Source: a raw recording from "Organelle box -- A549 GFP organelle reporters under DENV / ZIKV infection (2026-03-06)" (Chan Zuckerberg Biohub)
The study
Live human A549 lung adenocarcinoma cells, each well carrying one GFP-tagged organelle marker, were imaged in 3D every 6 h on a spinning-disk confocal in two uninfected wells, a Dengue-infected well and a Zika-infected well. The collection allows one marker to be compared across conditions; nobody chose this field for what it shows.

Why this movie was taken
It is one of 9 fields from Dengue well C5. Left panel: GFP-tagged ATP1B3, a plasma membrane marker, as a maximum projection that may not span the whole cell depth, shown with gamma 0.7 and fixed contrast; the brightest parts can saturate. Right panel: label-free phase of the same field, one plane, reconstructed from brightfield. Scale 0.353 µm per pixel. There are only 4 frames, at 0, 6, 12 and 18 h after the first; filming began a few hours after virus was added, at an unstated dose. No channel reports which cells are infected. Cells can move, divide or detach unseen between frames. Bleaching, drift and focus are uncorrected. Fields of one well may overlap and are not independent replicates.

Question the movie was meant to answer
Do the distribution or brightness of ATP1B3-GFP, or the shape, number and arrangement of the cells, change over 18 h in a Dengue-exposed well, and does any change differ from the uninfected and Zika wells?

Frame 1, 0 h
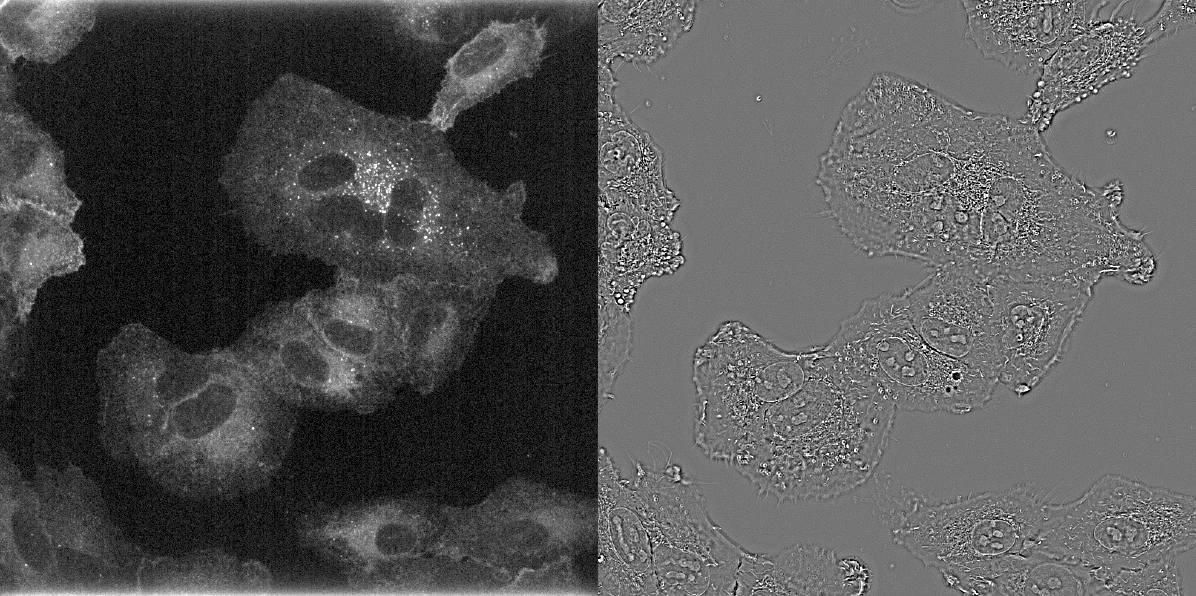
These are human A549 lung carcinoma cells carrying GFP on ATP1B3, the β3 subunit of the Na,K-ATPase. From other work, β subunits pair with the catalytic α subunit in the ER and let the pump leave for the plasma membrane, where it exports three sodium ions for two potassium ions per ATP. Dengue enters by endocytosis and replicates on remodelled ER membranes, so infection could alter the pump's synthesis, delivery or retrieval, or the cells' attachment and survival.

A few hours after virus was added, the cells are attached and well spread in loose islands, with bare substrate they could still move or grow into. ATP1B3 covers their thin lamellae and strengthens along some contacts, where two membranes meet side-on. Nuclei exclude it, while a haze beside them probably combines pump in the ER and Golgi with membrane over the thicker cell centre. The largest cell, apparently with several nuclei, concentrates ATP1B3 in bright puncta between them, probably endosomes or lysosomes; its neighbours have few. A narrow cell touching its edge is brighter, perhaps because it is thicker or expresses more.

No cell is clearly rounded or dying. Neither the puncta nor the multinucleation identifies infection, since both can occur in uninfected A549 cells.

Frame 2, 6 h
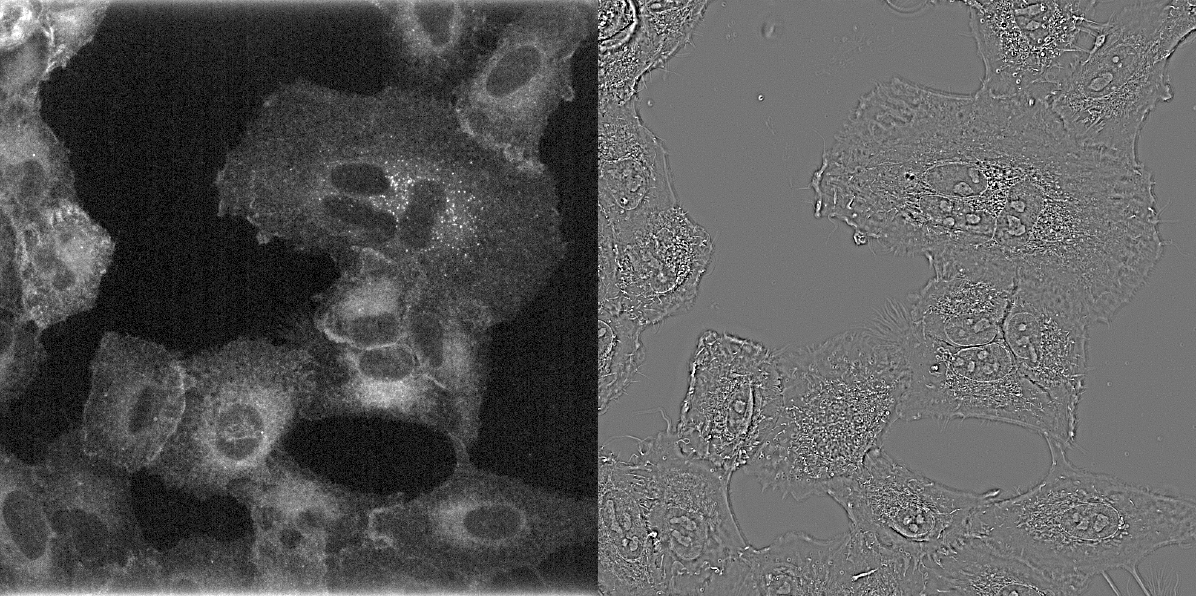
The cells are still motile and adherent, and over six hours they spread and join their islands, so bare substrate falls from about 39% to 28% of the field. The middle cells now meet the lower group through lamellae and a thin strand, enclosing an oval gap of about 1,100 µm². The largest cell has replaced its narrow, ruffled protrusion with a broad lamella, which probably reflects actin-driven spreading. The narrow cell beside it has flattened and dimmed, supporting thickness as part of its earlier brightness.

In the middle cluster, two cells already in contact have packed closer, and ATP1B3 outlines their shared border somewhat more sharply. Adhesion may hold the pump there (in other epithelia, β subunits of neighbouring cells bind each other [PMC8192048]), but taller side membranes seen edge-on would look the same. Internal ATP1B3 beside both nuclei has brightened modestly, most in the lower cell, which suggests more pump in the ER and Golgi or a thicker cell centre.

The largest cell's puncta are dimmer but still sit among its three nuclei. Typical cell brightness in the field has not fallen, so uniform bleaching is an unlikely cause; turnover or focus remain possible.

One cell cut off by the upper corner looks rounded, possibly dividing or detaching. Nothing here is specific to Dengue.

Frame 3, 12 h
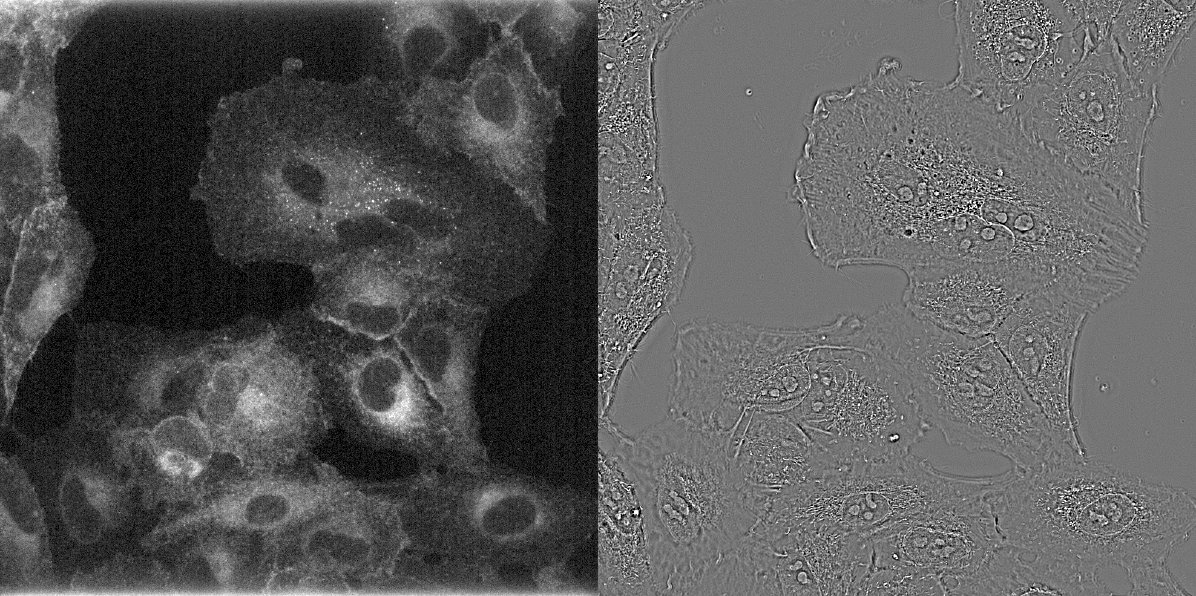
The cells keep closing ranks rather than pulling apart, so adhesion and motility seem intact. The lower-left cells have moved together and overlap, filling the small gap beneath them, while the oval of bare substrate has shrunk to a crescent of about 310 µm² as the lower cell of the close pair spread towards it. That cell's nucleus is now farther from its partner's, yet ATP1B3 still marks their border and a line against the neighbour beside it, so the contact signal outlasts the tight packing.

Internal ATP1B3 is gathering beside some nuclei. In the lower cell of the pair, the patch present at 6 h has brightened from about four to six times the typical cell signal and become a tighter crescent against the nucleus. A lower-left cell holds a ring-like mass of about 140 µm² pressed against its nucleus. ATP1B3 also rims several nuclei and, because the nuclear envelope is continuous with the ER, this probably shows pump in the ER, with Golgi and cell thickness adding to the patches. Dengue's ER remodelling could enlarge this pool, but bright perinuclear patches also develop in uninfected wells.

The largest cell's nuclei have shifted, one moving away from the other two, with fewer bright puncta still between them. The extra nucleus in the lower-left group could reflect division or migration. The rounded corner cell is no longer identifiable, so its fate is unknown.

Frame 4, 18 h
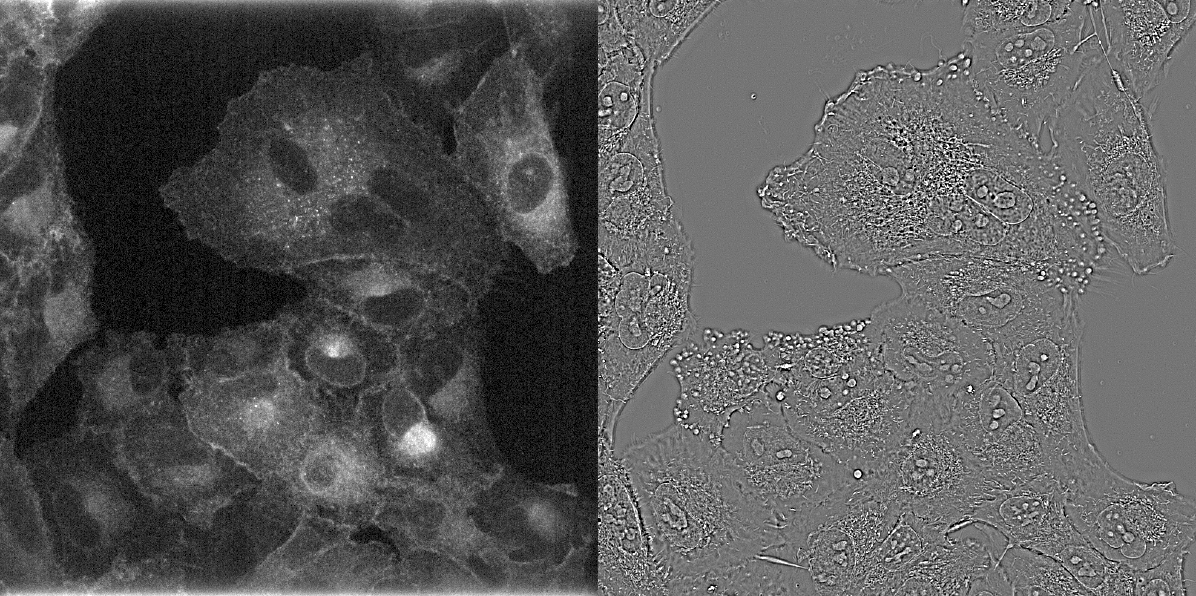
Two middle cells now hold their internal ATP1B3 in compact masses beside the nucleus, continuing the gathering seen at 12 h. The masses measure about 50 and 120 µm², shine six to seven times above the typical cell signal, and sit against flattened or indented nuclei whose rims still carry signal. They occupy the area where one cell had a bright crescent at 12 h, so they could be in its daughters, or a neighbour may have moved in. The rim points to pump in the ER. In other work, Zika and Dengue draw ER into perinuclear replication compartments, with Zika's largest ones measuring 50–300 µm² [PMC10754076], so infection is plausible. It is unproven, because uninfected wells also contain juxtanuclear ATP1B3 patches beside indented nuclei, though usually broader and dimmer, and Golgi pump could look similar.

Cells have filled the crescent of bare substrate, and more nuclei crowd the area, by migration, division or both. The largest cell and its right-hand neighbour have come apart, leaving a gap and fine fibres, while the largest cell pushes out on its other side; this fits migration and local retraction as well as weaker adhesion. Beads line its margins and cover cells at the free edge of the lower-left group. They are probably blebs or retraction remnants, and uninfected wells carry similar beads, so they do not mark infection. No cell is clearly dead.

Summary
A549 cells make ATP1B3 in the ER, where from other work it pairs with the Na,K-ATPase α subunit before the pump moves through the Golgi to the plasma membrane. At 0 h, ATP1B3 covered well-spread cells in loose islands and strengthened at some contacts. The largest, multinucleate cell held bright puncta, probably endosomes or lysosomes. By 6 h, cells had extended lamellae and joined islands around an oval of bare substrate, and one tightly packed pair had a sharper shared border. By 12 h, spreading had narrowed the oval to a crescent, while perinuclear ATP1B3, already present at 0 h, had brightened and tightened in some cells. By 18 h, the crescent was filled and more nuclei crowded the area, by division, migration or both. Two middle cells held compact juxtanuclear masses, the largest cell had separated from its right-hand neighbour, and beads lined some margins. Most cells stayed spread and attached, and none was clearly dead.

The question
Partly. ATP1B3 distribution changed in some cells: the largest cell's puncta dimmed steadily (about 115 bright ones at 0 h, 37 at 18 h), while juxtanuclear signal tightened into masses at 12 and 18 h. Surface and contact signal persisted. Typical cell brightness in the field stayed nearly level, but focus, thickness and bleaching are uncorrected. Bare substrate fell from about 39% to 20%, and the middle grew more crowded; cells in uninfected fields also filled gaps.

Compared by one automated criterion, compact juxtanuclear patches rose from 1 to 4 in this field and 0 to 13 in another field of the same Dengue well. They did not clearly rise in one Zika field (5 to 4) or three uninfected fields (0 to 0, 2 to 3, 0 to 0). This suggests more compaction in the Dengue well, but the count can include ordinary perinuclear patches or cell edges and was not divided by cell number. Broader perinuclear brightening also occurred in uninfected wells. With one Dengue well and no infection label, a viral cause is not established.

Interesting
1. The two masses at 18 h, about 50 and 120 µm², sit against indented nuclei, and a lower-left cell already had a ring-like mass of about 140 µm² at 12 h. They could be viral ER compartments (Zika's largest measure 50–300 µm², and Dengue forms them too [PMC10754076]), Golgi-held pump or aggregated tagged protein. Uninfected cells have broader, usually dimmer patches. Confidence in the structures is high, in a viral cause low to moderate. Co-stain for Dengue NS3 or double-stranded RNA, ER and Golgi, and count per cell in all wells.

2. Beads line margins at 18 h where the largest cell retracted and at the lower-left free edge. They could be blebs, shed vesicles or migrasomes, which form on retraction fibres [PMC11187097]. The narrow cell had them at 0 h, and an uninfected field shows heavily beaded cells at every time point, so infection is not needed. Confidence in a cause is low. Image every few minutes with a membrane dye and an apoptosis reporter.

3. The largest cell's nuclei rearrange as its puncta fade. Microtubule-driven transport could move nuclei and vesicles, though turnover or focus could explain the fading. Confidence is moderate for nuclear movement, low for a link. Track LAMP1, microtubules and nuclei, with and without nocodazole.

